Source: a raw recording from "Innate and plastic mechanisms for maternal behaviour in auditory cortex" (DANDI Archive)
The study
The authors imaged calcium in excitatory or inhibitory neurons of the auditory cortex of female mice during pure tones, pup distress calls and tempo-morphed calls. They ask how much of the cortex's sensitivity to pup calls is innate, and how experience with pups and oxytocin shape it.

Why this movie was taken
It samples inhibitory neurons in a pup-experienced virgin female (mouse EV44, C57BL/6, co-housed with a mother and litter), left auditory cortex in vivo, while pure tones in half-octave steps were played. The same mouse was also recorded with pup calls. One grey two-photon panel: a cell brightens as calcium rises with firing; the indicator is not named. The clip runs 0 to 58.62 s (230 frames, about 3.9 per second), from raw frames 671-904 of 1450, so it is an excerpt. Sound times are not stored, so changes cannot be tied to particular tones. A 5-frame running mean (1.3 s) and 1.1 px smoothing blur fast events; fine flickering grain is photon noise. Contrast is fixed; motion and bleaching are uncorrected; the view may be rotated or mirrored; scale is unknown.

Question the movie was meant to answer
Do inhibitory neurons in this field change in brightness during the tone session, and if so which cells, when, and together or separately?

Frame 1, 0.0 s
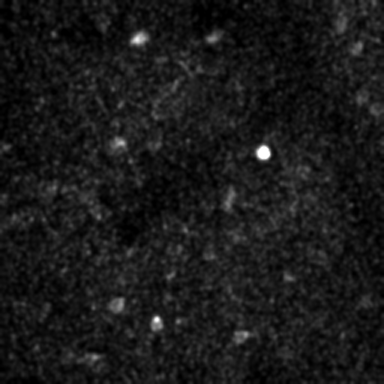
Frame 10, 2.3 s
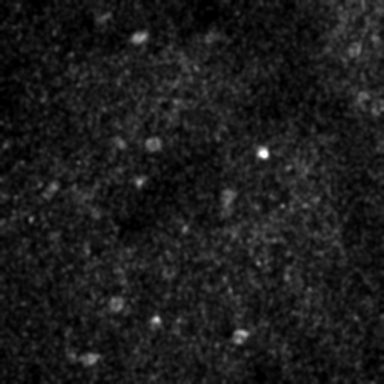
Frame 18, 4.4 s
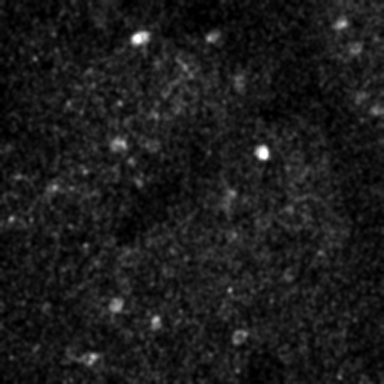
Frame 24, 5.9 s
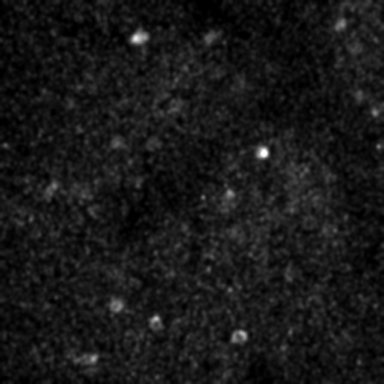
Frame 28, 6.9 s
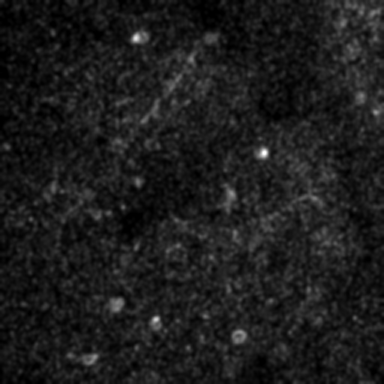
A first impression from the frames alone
Two sets of fine processes seem to alternate with the high and low states of the co-varying pair. Seen: near high phases of the upper-left and left-hand somata (about 4.4, 8.2, 12.0, 31.7, 40.2, 47.9-48.4 and 56.8 s) a short straight neurite shows below the upper somata. Near several lows (about 6.9, 22.0, 45.1, 53.0 and 58.6 s) an oblique or branching process above the pair shows instead. The notes treat these singly; together they look like two states. Inference: the simplest reading is two preferred depths, which would make much of the shared rise and fall refocusing. A less likely reading is two groups of neurites active in alternation. The pattern is imperfect: 8.2 and 13.3 s show parts of both, and the lows near 2.3 and 46.6 s show neither clearly.

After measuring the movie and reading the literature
Fine processes brighten with two inhibitory cells, without alternating
In one minute of one mouse's auditory cortex during tones, two inhibitory cells brightened and dimmed together with a short branch and 37 of 202 fine structures, while a second process flared on its own schedule, which fits shared activity better than the microscope slipping between two depths, although no depth scan exists to prove it.

The tests that would settle the cause, a z-stack or structural channel, neurite tracing and sound or arousal records, do not exist here. What follows is one 59 s clip of one mouse.

The first reader saw two sets of fine processes trade places as two inhibitory somata rose and fell, and suggested a focal plane hopping between two depths. Half of the observation holds. The somata co-vary (r=0.81), and the short straight neurite follows both (0.69, 0.66) and is three-fold brighter at highs. Non-overlapping frames give the same values, so the running mean did not create them.

The oblique process does not play the opposite part. It is equally bright at lows and highs, is unrelated to either soma, and is bright together with the straight neurite in 14 frames where 16.5 are expected. Only 1 of its 4 bright episodes is a clear low. A tiny third process and the upper end of the oblique one are weakly opposed, the only trace of a swap.

The depth idea was tested as proposed, and the first result went for it: masked background predicts the pair (0.83-0.84) and removing it lowers the correlation to about 0.5. Background contains neurites, so co-activity would do the same. Other measurements separate the two better. Of 202 fine structures, 37 rise with the pair and 1 falls; when structures are picked from the low state itself and tested on held-out blocks, risers exceed chance and fallers do not. Distant structures chosen in one half follow the somata in the other. Soma B triples in brightness with little change of shape. The straight neurite leads both somata by about 0.3 s, which refocusing would not give.

Movement is not excluded. The pair correlates with sideways shift (-0.30, 0.43), and 7 of the 8 structures tied to that shift also follow the pair, so a movement signal here is one-signed too. My movement control gave opposed signs in only 1 of 2 recordings. Removing shift still leaves the pair at 0.81 and the count at 36 to 0. The lead of the distant specks is not secure.

I infer shared activity in the two cells and a set of thin processes, the straight one probably a dendrite of the upper-left cell, with some movement contribution possible.

The field does not recur; a similar pattern is clear in 1 of 4 other movies, where one soma shows the opposite sign. The source paper could not be read. Neurite signal preceding soma signal is known in striatal interneurons (PMC6338468) and synchrony within cortical interneuron types in visual cortex (PMC6557841). This is probably a new instance of known behaviour; the alternation is not borne out.

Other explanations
Activity plus a movement or focus contribution that inflates part of the shared signal: about 20%. Compatible with all measurements; favoured by the shift correlations and by B's peak during the 12-14 s shift. Against a large share: r(A,B) stays 0.81 after removing shifts.

Two preferred depths drive the pair and swap N1 for N2: about 12%. For: background score, N3, upper N2. Against: whole N2 unrelated, 37 to 1 signs, stable soma profiles, N1 lead, indifferent somata.

Two neurite groups active in alternation: under 3%; both bright at chance.

Glow from saturated somata: under 2%; distant set lies over 75 px from A and 35 px from B.

Running mean, smoothing or excerpting: the averaging does not create the correlations (non-overlapping frames agree), but it blurs lags, and 59 s may not represent the 1450-frame session.

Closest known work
PMC6338468 (passages read), nearest: in striatal cholinergic interneurons neurite fluorescence reflects collective spiking and precedes somatic signal. Same: labelled neurites and somata rise together, neurite first. Differs: striatum, endoscope, diffuse neuropil. Left as new: individually resolved neurite and puncta with two somata in auditory cortex during tones, in one clip.

PMC6557841 (passages read): strong within-type synchrony of cortical PV, VIP and some SST somata. Differs: visual cortex; somata in the passages read.

PMC9279161 (passages read): inhibitory correlations higher within subclass, with state modulation. Differs: visual cortex; identified somata.

PMC7318612 (passages read): z-motion changes boutons strongly and somata little. Bears on the rival; used a vessel-marker volume absent here.

PMC8360660 (passages read): co-active putative neurogliaform cells; anaesthetised rat, evoked.

PMC6664352 (passages read): calcium decays faster in proximal dendrite than soma (for pyramidal-type data there).

PMC6226614 (passages read): layer 1 interneurons and SST axons in auditory cortex, in learning.

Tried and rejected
- Alternation of N1 and N2: rejected.
- N2 anticorrelation after dropping the 7 s event (0.13, 0.21) or high-pass filtering (-0.14 to 0.07): not found.
- In-plane drift as sole cause of r(A,B): removing it leaves 0.81.
- Saturation of A: unclipped rim agrees.
- Running-mean artefact: non-overlapping frames agree.
- Selection of structures from a mean image biased against low-state ones: tested, positives still exceed null, negatives do not.
- A general neurite-first rule: withdrawn. N1 and the basal branch of B lead; puncta are marginal and the other B branch does not lead.
- Background-score regression: ambiguous. A first version returned no output.
- A-only or B-only structures (14, 13): not null-tested, not claimed.
- N1-C link (0.39; 0.53 with puncta removed), resting largely on a peak near 48.6 s: not pursued.

